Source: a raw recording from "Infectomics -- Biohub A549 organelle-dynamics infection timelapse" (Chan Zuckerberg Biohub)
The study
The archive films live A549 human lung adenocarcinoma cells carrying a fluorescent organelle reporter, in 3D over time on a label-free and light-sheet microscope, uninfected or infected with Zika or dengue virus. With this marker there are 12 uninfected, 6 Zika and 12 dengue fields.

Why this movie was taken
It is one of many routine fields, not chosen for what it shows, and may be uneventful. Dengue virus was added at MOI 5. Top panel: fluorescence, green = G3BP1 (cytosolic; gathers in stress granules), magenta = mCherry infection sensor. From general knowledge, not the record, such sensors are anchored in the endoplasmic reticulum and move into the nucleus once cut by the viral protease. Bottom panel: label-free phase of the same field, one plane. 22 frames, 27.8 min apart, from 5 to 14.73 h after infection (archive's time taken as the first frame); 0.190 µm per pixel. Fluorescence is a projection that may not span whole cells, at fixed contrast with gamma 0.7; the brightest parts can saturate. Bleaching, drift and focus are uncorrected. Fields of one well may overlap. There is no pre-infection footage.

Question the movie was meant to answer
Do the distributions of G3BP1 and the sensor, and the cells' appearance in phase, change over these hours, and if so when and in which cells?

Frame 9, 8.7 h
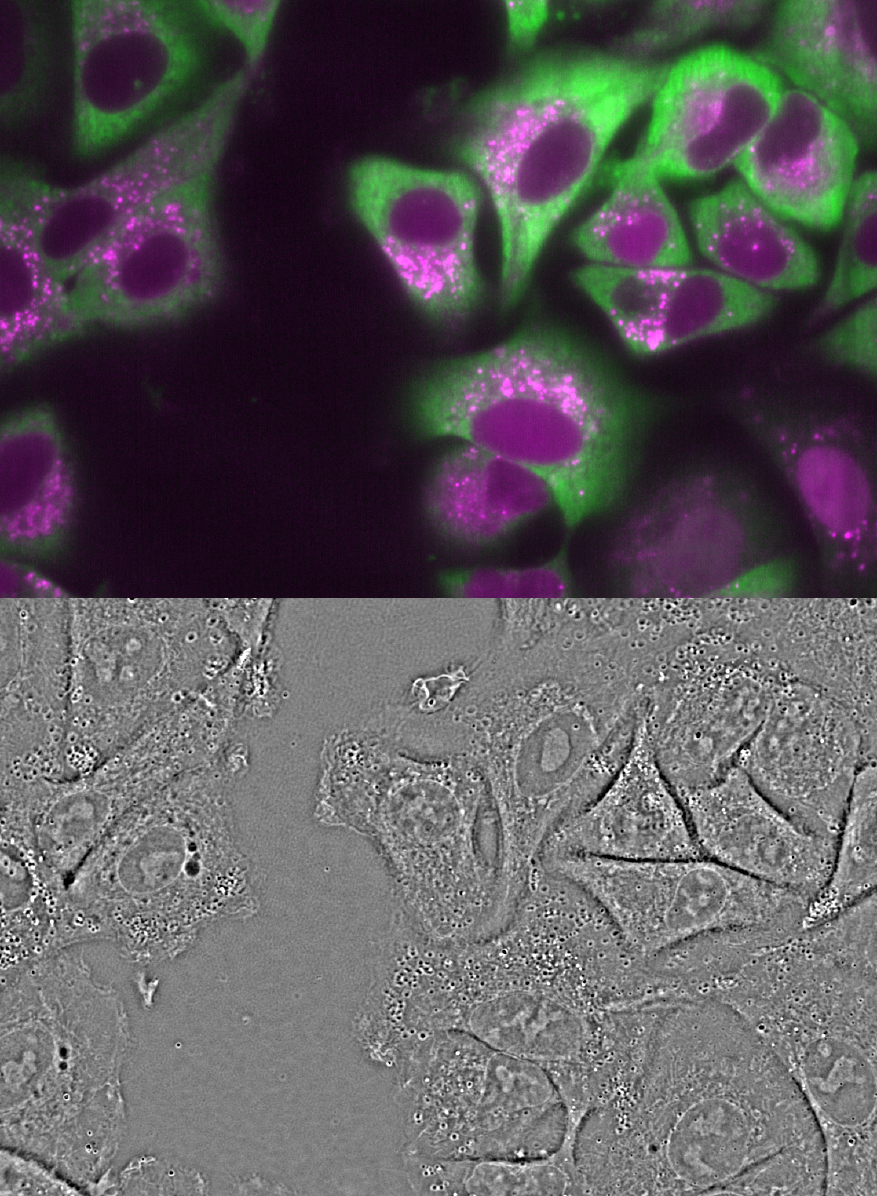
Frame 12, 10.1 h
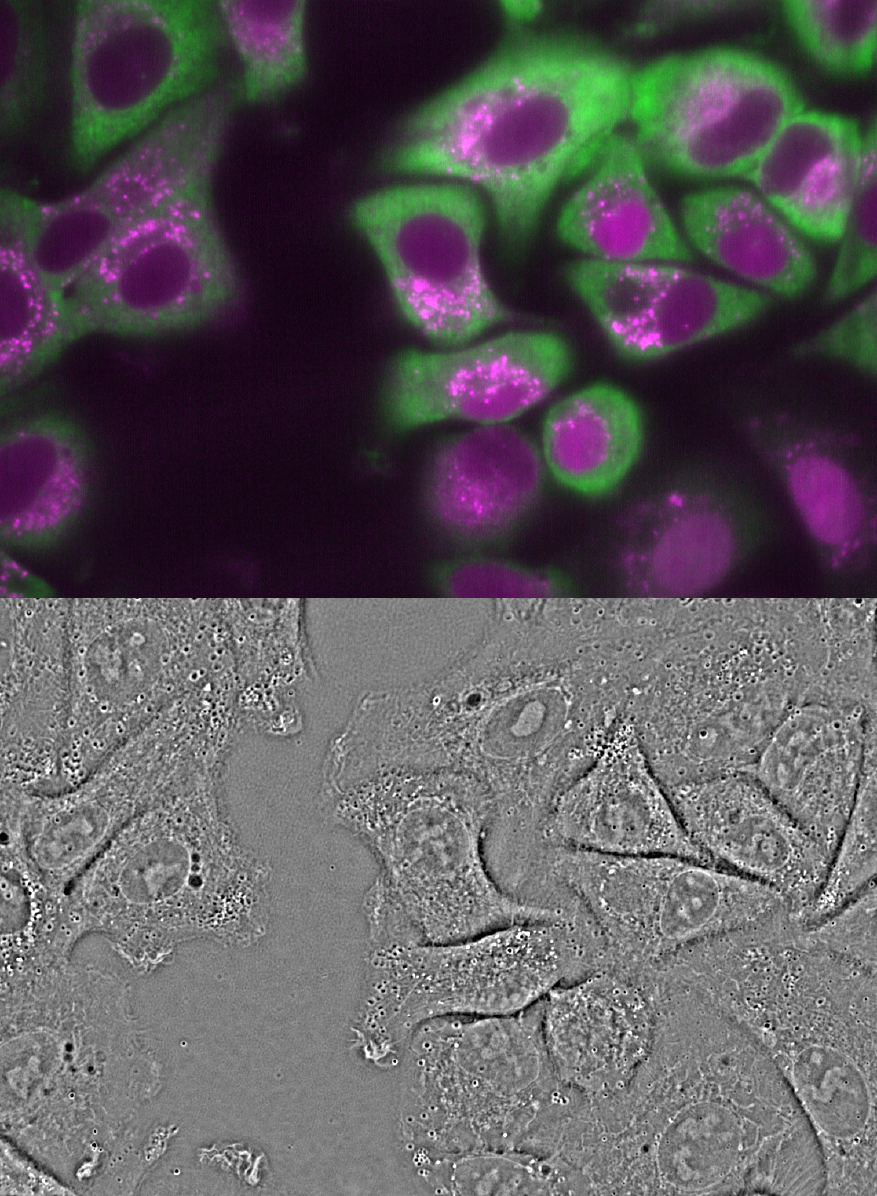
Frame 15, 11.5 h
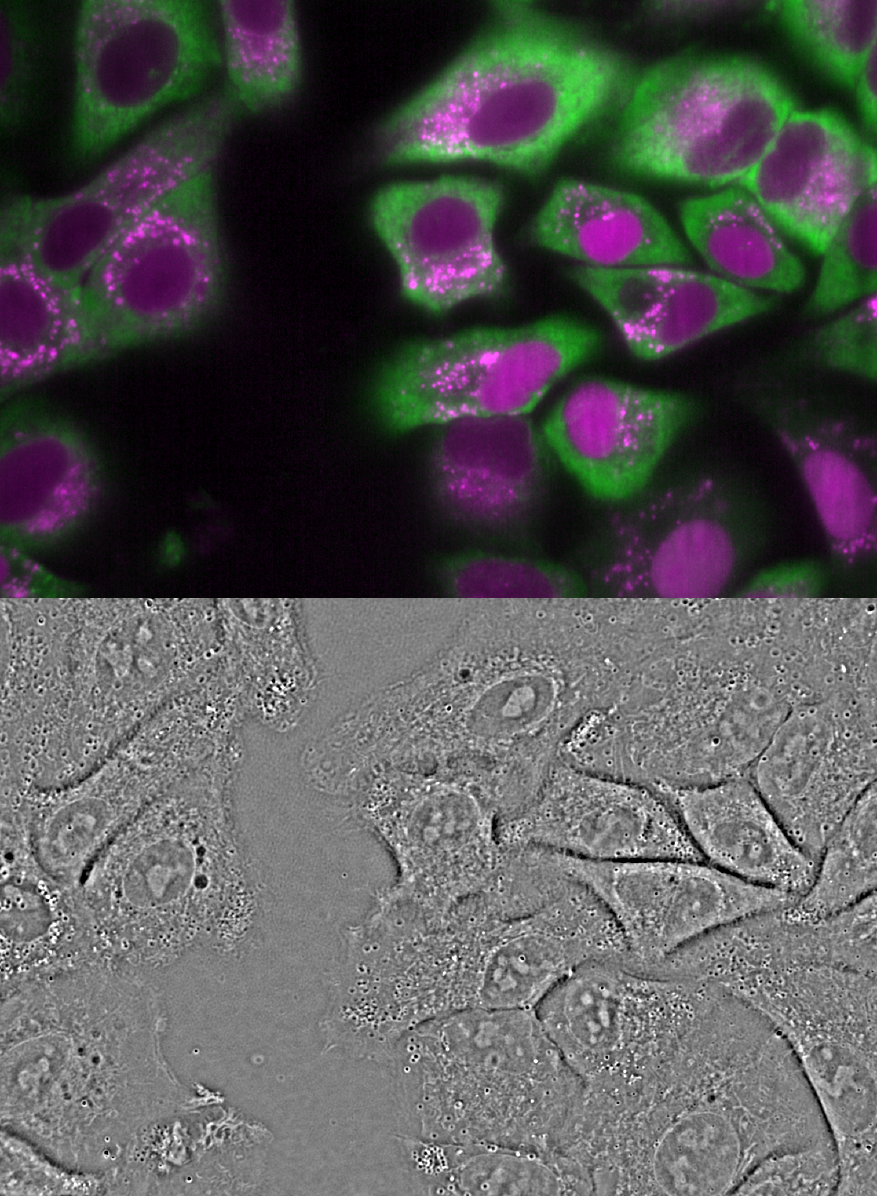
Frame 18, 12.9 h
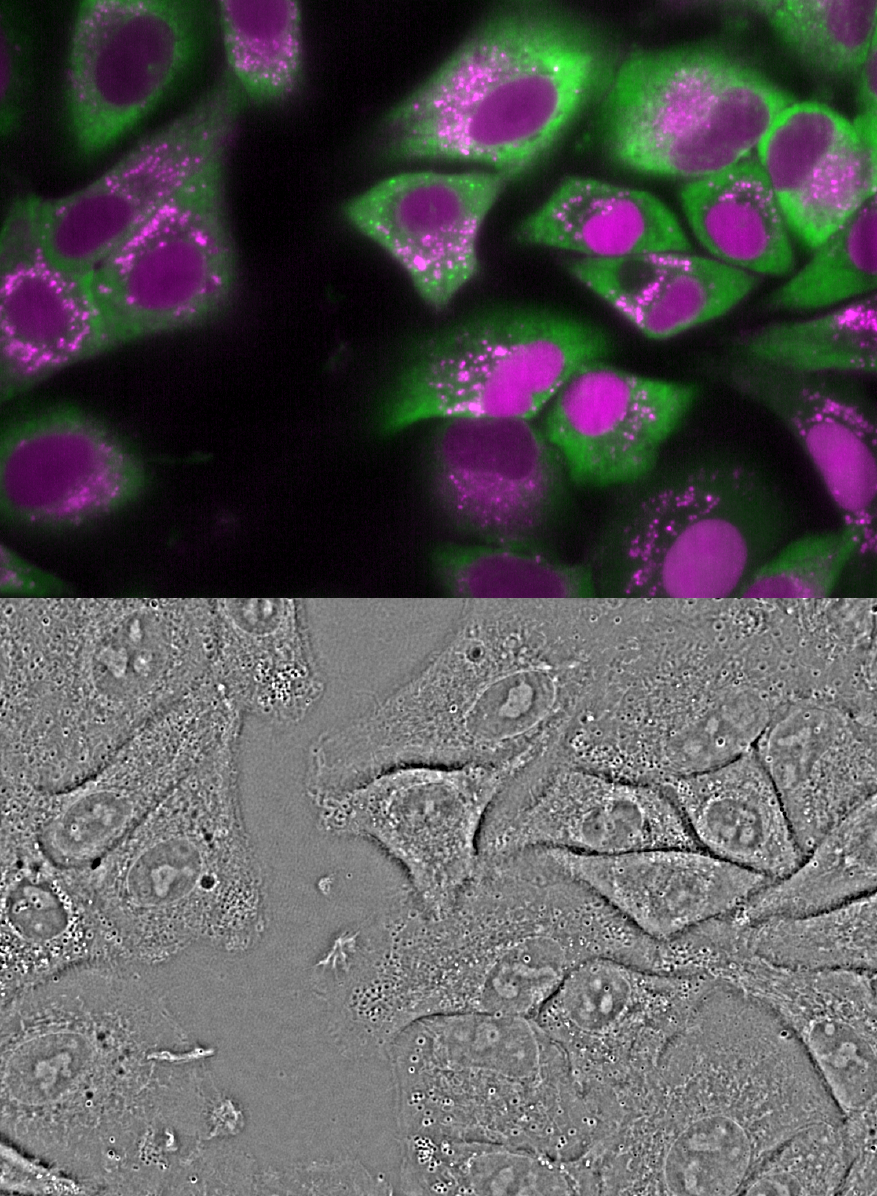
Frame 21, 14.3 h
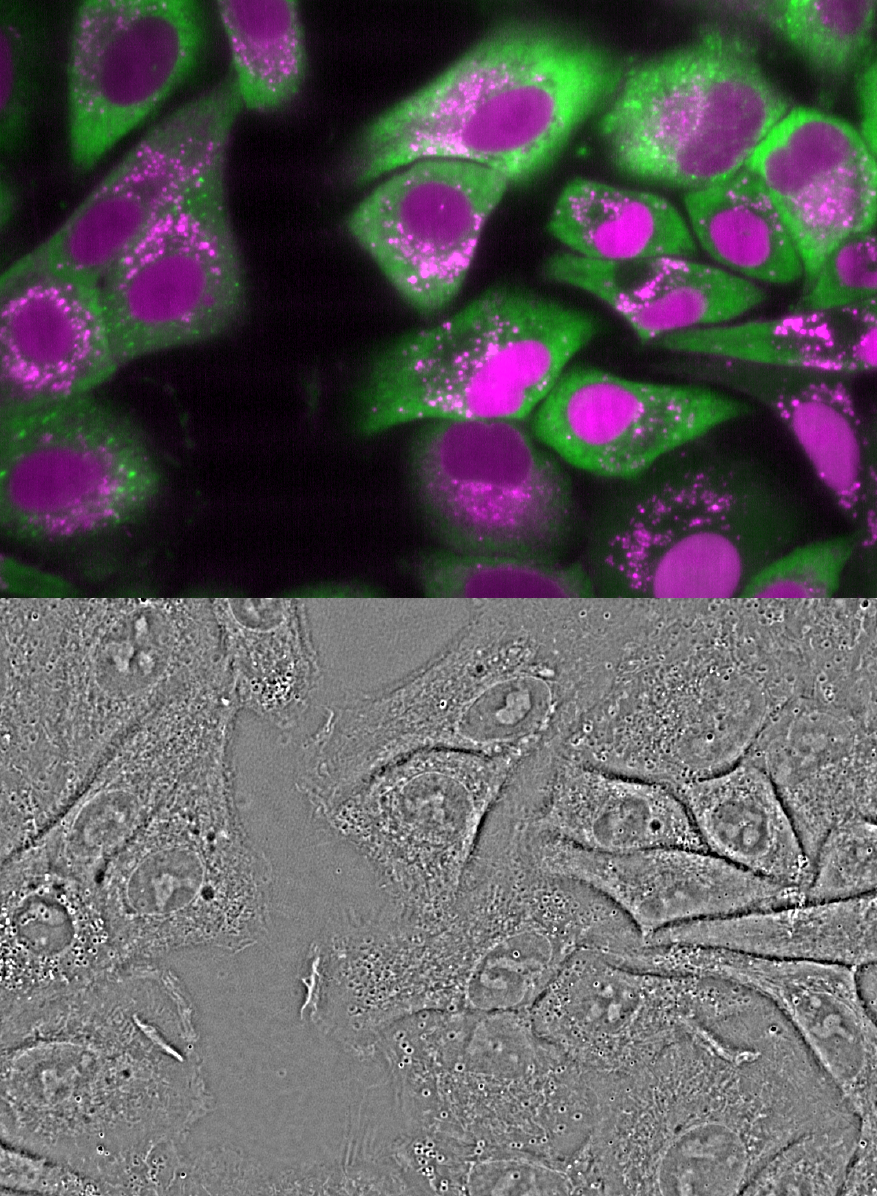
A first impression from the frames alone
Both daughters of a sensor-positive mother become the brightest cells. Seen: the mother's nuclear mCherry had about doubled before she rounded. Both daughters keep rising for hours after their envelopes closed, while the first- and second-division daughters stay much dimmer. Inference: active replication sites or protease may pass to both daughters. Alternatively, mitotic ER reorganisation might expose more sensor to a protease already present. This is one lineage.

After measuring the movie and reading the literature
Two daughters keep a dividing cell's dengue signal
In one dengue-exposed cell whose infection sensor had already begun to respond, both daughters went on brightening after division, but undivided cells brightened as much, and sister cells, though they ended at similar levels, did not brighten at more similar rates than unrelated cells.

First, what went against the idea. If daughters inherit the course of an infection, sisters should brighten at similar rates. In seven sister pairs they did not do so more than unrelated cells (p=0.14 and 0.24). A viral stain, the decisive test, cannot be made on these films.

The event itself is real, in one lineage. A large cell in the lower middle of the field doubles her nuclear sensor signal, from 161 to 330, before rounding at frame 11. Both daughters then climb, to a saturated 1000 and to 884 at the end. The daughters of the other two divisions end much dimmer.

The pair is not set apart. S1, a neighbour not seen to divide, outshines both daughters at frames 12 and 14 and one of them at the end. Six of 22 undivided dengue cells end above 700, against 3 of 18 daughters, and the two groups have indistinguishable final levels (p=0.96). Dividing is neither needed nor enough for a strong response.

Mitosis does not make the rise faster. The mother's log slope was 0.233 per hour and her daughters' 0.204 and 0.195; in six families the change in pace lies well within that of undivided cells. The signal does step up across division by more than the undivided median in five of six families, at the 91st percentile here. Uninfected daughters step by up to a similar amount, and rounding under a partial-depth projection could contribute, so a small effect of ER reorganisation is neither shown nor excluded. The prolonged rise appears in none of three uninfected movies and matches a published sensor of this kind (PMC9640912).

What remains is resemblance in final level. Nine of nine filmed pairs measured at the last frame differ by only 0.10-0.22 log units, against a median of 0.61 for unrelated cells and 0.44-0.64 for unrelated neighbours. Re-pairing daughters in field_C_4_002000 gives p=0.0004, or 0.023 without two pairs at the edge. Shared sensor amount is the simplest reason: the first-frame level predicts the last (Spearman 0.71), uninfected sisters are mostly alike, and sisters are known to share reporter activity without any virus (PMC6418128). A possible tenth pair, S1 and S2, would break the pattern.

So, an early-responding cell divided and both daughters kept responding. What they inherited is untested. The sensor-bearing dengue fields are from one well, and nuclei were chosen by hand. The record reports none of this.

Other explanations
1. Shared sensor amount, not shared infection, makes sister levels alike. For: first-frame nuclear level predicts the last-frame level (Spearman 0.71, n=22 undivided; 0.70, n=9 mothers to daughters); uninfected sisters are mostly alike (0.03, 0.10, 0.11, 0.33; unrelated 0.29); slopes, which do not depend on sensor amount, are not more alike in sisters. Against: fold over the mother's first frame also matches (p=0.013), but sisters share that baseline, so this is weak. About 60% as the main cause of level resemblance.

2. Mitotic ER reorganisation exposes sensor to protease. For: the step across division is above the undivided median in 5 of 6 families, 91st percentile for M3. Against: an undivided cell (W4) goes 330 to 541 from f10 to f14; uninfected daughters step by up to +0.35; no lasting acceleration. A small one-time step is not excluded; as cause of the hours-long rise about 5%, as a contributor about 15%.

3. Cleaved nuclear mCherry re-imported after mitosis. Must contribute just after division; cannot by itself explain the near-doubling from f14 to f22.

4. Rounding, smaller nuclei or focus. M1a goes 164-238 and back; uninfected Xa goes 160 to 98. May explain the step, not the later rise, which continues in spread cells.

5. Saturation or black-level drop. See tried_and_rejected.

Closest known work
PMC9640912 (opened; passages read), the nearest: an ER-anchored, protease-cleaved NLS reporter in DENV-infected U2OS cells. Nuclear signal starts about 8 h after infection, rises linearly (Fig. 7C, 23 infected cells) and does not rise in mock cells. Same: kind of sensor, onset, prolonged rise, flat controls. Differs: cell line and construct; no mention of mitosis or sister cells in the passages returned. Its supplementary movies may show divisions; not seen. Left as new: one lineage followed through division, and level resemblance of sisters.

PMC6418128 (opened; passages read): sister mouse ES cells have strongly correlated reporter transcription. Same: sister resemblance. Differs: no virus. It makes shared sensor expression a likely cause.

PMC8100109 (abstract only; not opened): single-cell poliovirus replication kinetics; the abstract does not mention lineages.

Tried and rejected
- Mitosis speeds up the response: slope changes in 6 families lie at the 22nd-74th percentile of undivided cells.
- Uniquely bright pair: S1 and W4 match it.
- Sister slopes alike: not supported. M3a and M3b differ by 0.105 per h over f18-22, though M3a saturates there.
- S1 and S2 as a further pair: small neighbours at f1, division not filmed, left out of the sister count. If sisters, they differ by 0.56 log units, which would break the 9 of 9 pattern.
- Unlike M3, the steeper post-mitotic rise in families B, C and D is not mere continuation of the mother's slope; undivided cells steepen likewise.
- Saturation: hides brightness in M3a at f22. Black level: falls about 20 units at f13-14, subtracted; too small to make a rise of several hundred.
- Partial-depth projection: could alter single values when cells round or thicken, so the step across division is the least secure number; it cannot easily make an hours-long rise in spread nuclei that controls lack.
- Field overlap: correlation peaks between dengue fields (0.43-0.69) are mostly like those of dengue against uninfected fields (0.54-0.58); overlap not shown, small overlap not excluded.
- Total-sensor normalisation: not possible with saturated spots. No blind tracking; nuclei chosen by hand, interpolated between key frames in a check.

